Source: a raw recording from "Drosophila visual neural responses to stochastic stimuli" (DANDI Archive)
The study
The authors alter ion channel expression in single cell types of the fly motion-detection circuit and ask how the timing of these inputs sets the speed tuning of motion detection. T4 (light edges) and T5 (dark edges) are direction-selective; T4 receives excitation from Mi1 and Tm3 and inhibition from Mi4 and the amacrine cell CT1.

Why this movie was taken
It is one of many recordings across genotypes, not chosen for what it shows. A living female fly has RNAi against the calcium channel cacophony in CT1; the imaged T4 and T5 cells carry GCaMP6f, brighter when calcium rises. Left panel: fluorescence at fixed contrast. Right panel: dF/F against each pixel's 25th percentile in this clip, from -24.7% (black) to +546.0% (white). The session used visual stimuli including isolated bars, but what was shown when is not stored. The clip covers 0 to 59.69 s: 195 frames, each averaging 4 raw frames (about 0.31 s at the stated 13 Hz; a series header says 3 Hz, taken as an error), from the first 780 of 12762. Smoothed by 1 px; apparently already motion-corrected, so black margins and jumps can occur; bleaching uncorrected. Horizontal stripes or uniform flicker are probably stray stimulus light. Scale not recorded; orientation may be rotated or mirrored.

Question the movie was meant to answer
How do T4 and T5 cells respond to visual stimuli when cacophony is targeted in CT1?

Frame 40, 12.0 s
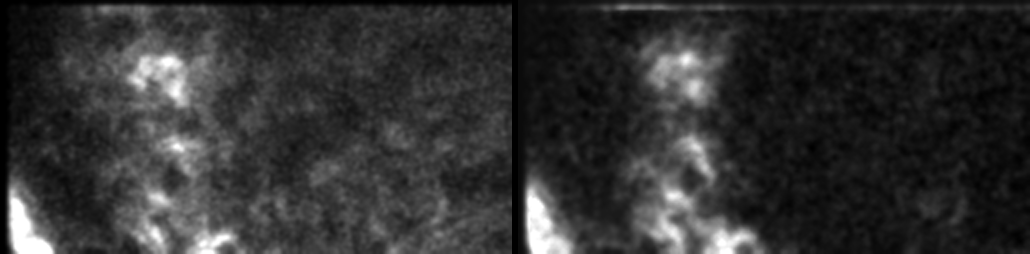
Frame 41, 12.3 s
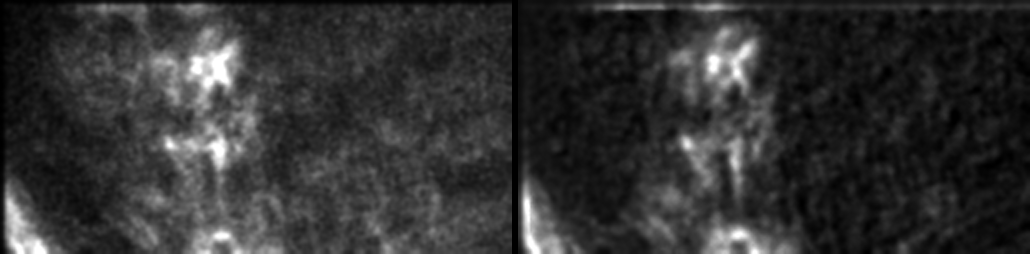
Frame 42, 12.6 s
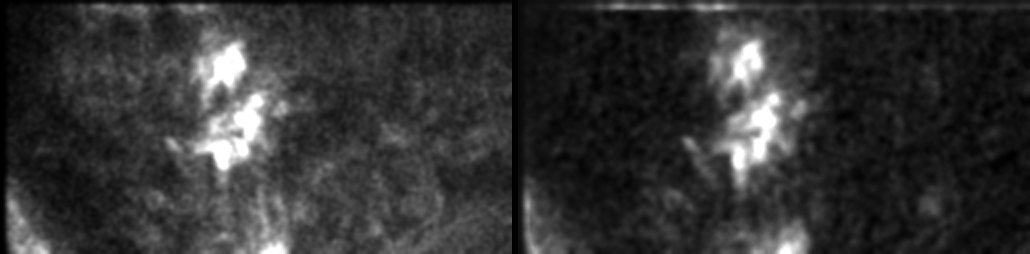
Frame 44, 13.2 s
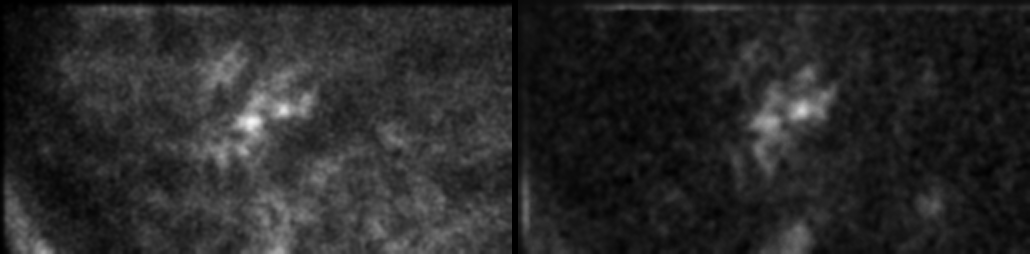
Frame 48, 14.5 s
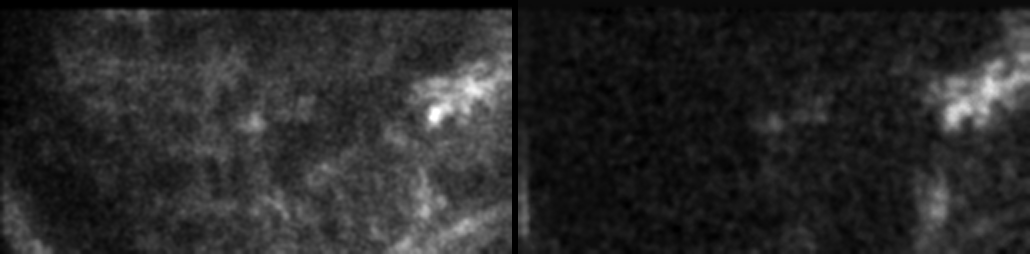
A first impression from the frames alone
The same middle terminals respond in nearly the same pattern to sweeps running in opposite directions. Seen: the close-ups at 12.6 and 34.2 s show the same upright neurite, bouton patch and branching upper group strongly active. The first sweep came from the corner side and the second from the far side. Known: a single T4 or T5 terminal normally responds much more to one direction along an axis. Inference: these sites may be broadly tuned, which weakened CT1 inhibition could cause, or terminals of cells with opposite preference may be unresolved here. It stands out because other sites in this fly answer mainly one direction, so any loss of selectivity would be local. Saturated dF/F at 12.6 s prevents ranking the amplitudes.

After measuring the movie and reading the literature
Same fly arbors answer opposite waves of activity
In one fly of five that could be compared, the same fine nerve branches lit up almost equally when activity swept the tissue one way and then the other, but the two other flies with the same genetic change did not show this close match, so its cause is unknown.

Three deciding tests could not be run: tuning from stimulus records, repeats of the same stimulus, and a driver-matched CT1 control. The cause is therefore untested.

T4 and T5 cells normally fire for motion one way and are quieter for the reverse. The first reader saw the same branches glow in two waves running opposite ways across the image. That is correct for one event pair in one fly. Peaks move right in the first event (rho +0.92) and left in the second (rho -0.89). Three of four named sites respond nearly equally (direction index -0.09, -0.04, +0.11); the upper group leans to the first wave, +0.26. Saturation compresses these amplitudes, but unsaturated pixels alone give a fine-pattern correlation of 0.80, and baseline label does not account for it.

The reader offered broad tuning from weak CT1 inhibition, or unresolved cells of opposite preference. The pixels do not decide. For the ordinary reading, the index grades from about +0.4 to -0.18 across the patch, as at a boundary; two of four other analysable flies, one CT1 RNAi and one Mi1 Slo, show adjacent bands of opposite preference, as adjacent lobula plate layers do; and two-way pixels occur in all four.

Against it, this fly has the largest two-way fraction of five (37-41%, against 15-33%). Only here, 1 of 5 analysable flies, do the waves light the same fine structure almost as well as consecutive frames do (0.95 of the ceiling, against 0.31-0.74). Separate interleaved arbors should match less. Cells tuned to another axis would fit that better (inference). Direction may not be the controlling variable: E4, running the same image way as E2, drives the sites less, and the opposite pair E1-E2 is more alike than two same-way pairs. Zero of two other CT1 RNAi flies show the match, which speaks against the knockdown as a sufficient cause, though its strength per fly is unknown.

Could processing have made it? Averaging four raw frames and 1 px smoothing, plus my own smoothing, can blend neighbouring arbors and raise apparent two-way response; a single optical plane mixes depth. They do not reverse the wave order, and every movie had the same processing. The excerpt is the first 780 of 12762 raw frames, so each event is one trial, and a chance pairing is possible. The fine-structure values are best-of-many frame pairs, selected the same way in each movie. The only analysable control is motion-damaged.

The nearest paper opened shows that blocking C2 and C3 raises null responses in T4/T5. The source paper could not be opened. What is left as new is one fly's unexplained match, which known layering or off-axis tuning may explain.

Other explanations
1. Cells tuned to another axis, or to orientation, so both opposite sweeps are off-axis and about equal (28%). For: it predicts the same arbors firing equally. Against: E1 and E2 are the strongest responses at the middle sites among the five events. Untested: tuning to other directions.
2. Stimuli that are not simple opposites (polarity, speed, bar or edge), or other labelled processes (17%). For: E4 runs the same image way as E2 (rho -0.69) yet drives the sites less, e.g. upper 201 against 1197; whole-map correlation is higher for the opposite pair E1-E2 (0.73) than for the same-way pairs E1-E5 (0.53, E5 cut short) and E2-E4 (0.30). Against: no stimulus record or cell identity to test it.
3. Weakened CT1 null-side inhibition making these cells bidirectional (10%). For: CT1 contacts the null side of T4/T5 dendrites; same-cell bidirectionality fits the fine-structure match. Against: 0 of 2 other CT1 RNAi flies show the match (0.21, 0.42), one of them has clean opposed bands, and a lower-left site in this fly is selective (538/1852). RNAi strength per fly unknown.
4. Saturation, drift, averaging or display scaling (5%). Against: r 0.80 survives masking and peak order reverses. Saturation and smoothing do inflate balance in amplitude.

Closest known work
Nearest opened: PMC13211874 (passages): blocking C2/C3 GABAergic cells raises null-direction responses and lowers T4/T5 direction selectivity. Same: less inhibition, more two-way response. Different: other cells, Kir2.1 block, population statistics over known stimuli. It says effects were weaker when direct GABAergic inputs to T4/T5 were blocked (citing Braun 2023 and Strother 2017, not opened). Left as new: only one fly's unexplained fine-structure match.
PMC8769539 (passages): T4/T5 axon terminals; both subtypes share only intermediate planes; tuning grades in space. Wild-type tuning map, direction known.
PMC7069908 (passages): review; adjacent lobula plate layers represent opposite directions; CT1 on the null side of the dendrite. Background for the mixing explanation.
PMC5582866 (passages): preferred-direction enhancement and null-direction suppression in all T4/T5 subtypes; no CT1 manipulation in the passages read.
PMC5047565 (passages): overlap of T4/T5 terminal regions for diagonal and matching cardinal motion, with little overlap for the other cardinals; not an opposite-sweep test.
PMC8371135 (passages): CT1 carries ON/OFF information to T5; no CT1 cacophony test in the passages read.

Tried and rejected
Saturation as the cause of the pattern match: rejected, r 0.80 unsaturated; its effect on amplitude balance is not excluded. Baseline label: rejected, partial r 0.79. Drift: small. Any two active events match: rejected, E1-E4 0.34-0.37, although E5 reaches 0.60 with E1. Better signal alone: not sufficient, as the ceiling-normalised ratio is still highest in main. CT1-linked excess of two-way pixels: not seen in the other two CT1 flies. Not run or not possible: tuning from stimulus records, all 12762 frames, driver-matched CT1 control, sparse labelling, and a trial repeat of E1 or E2. Mi1 control rec_15982947 was too weak for the fine-structure test.

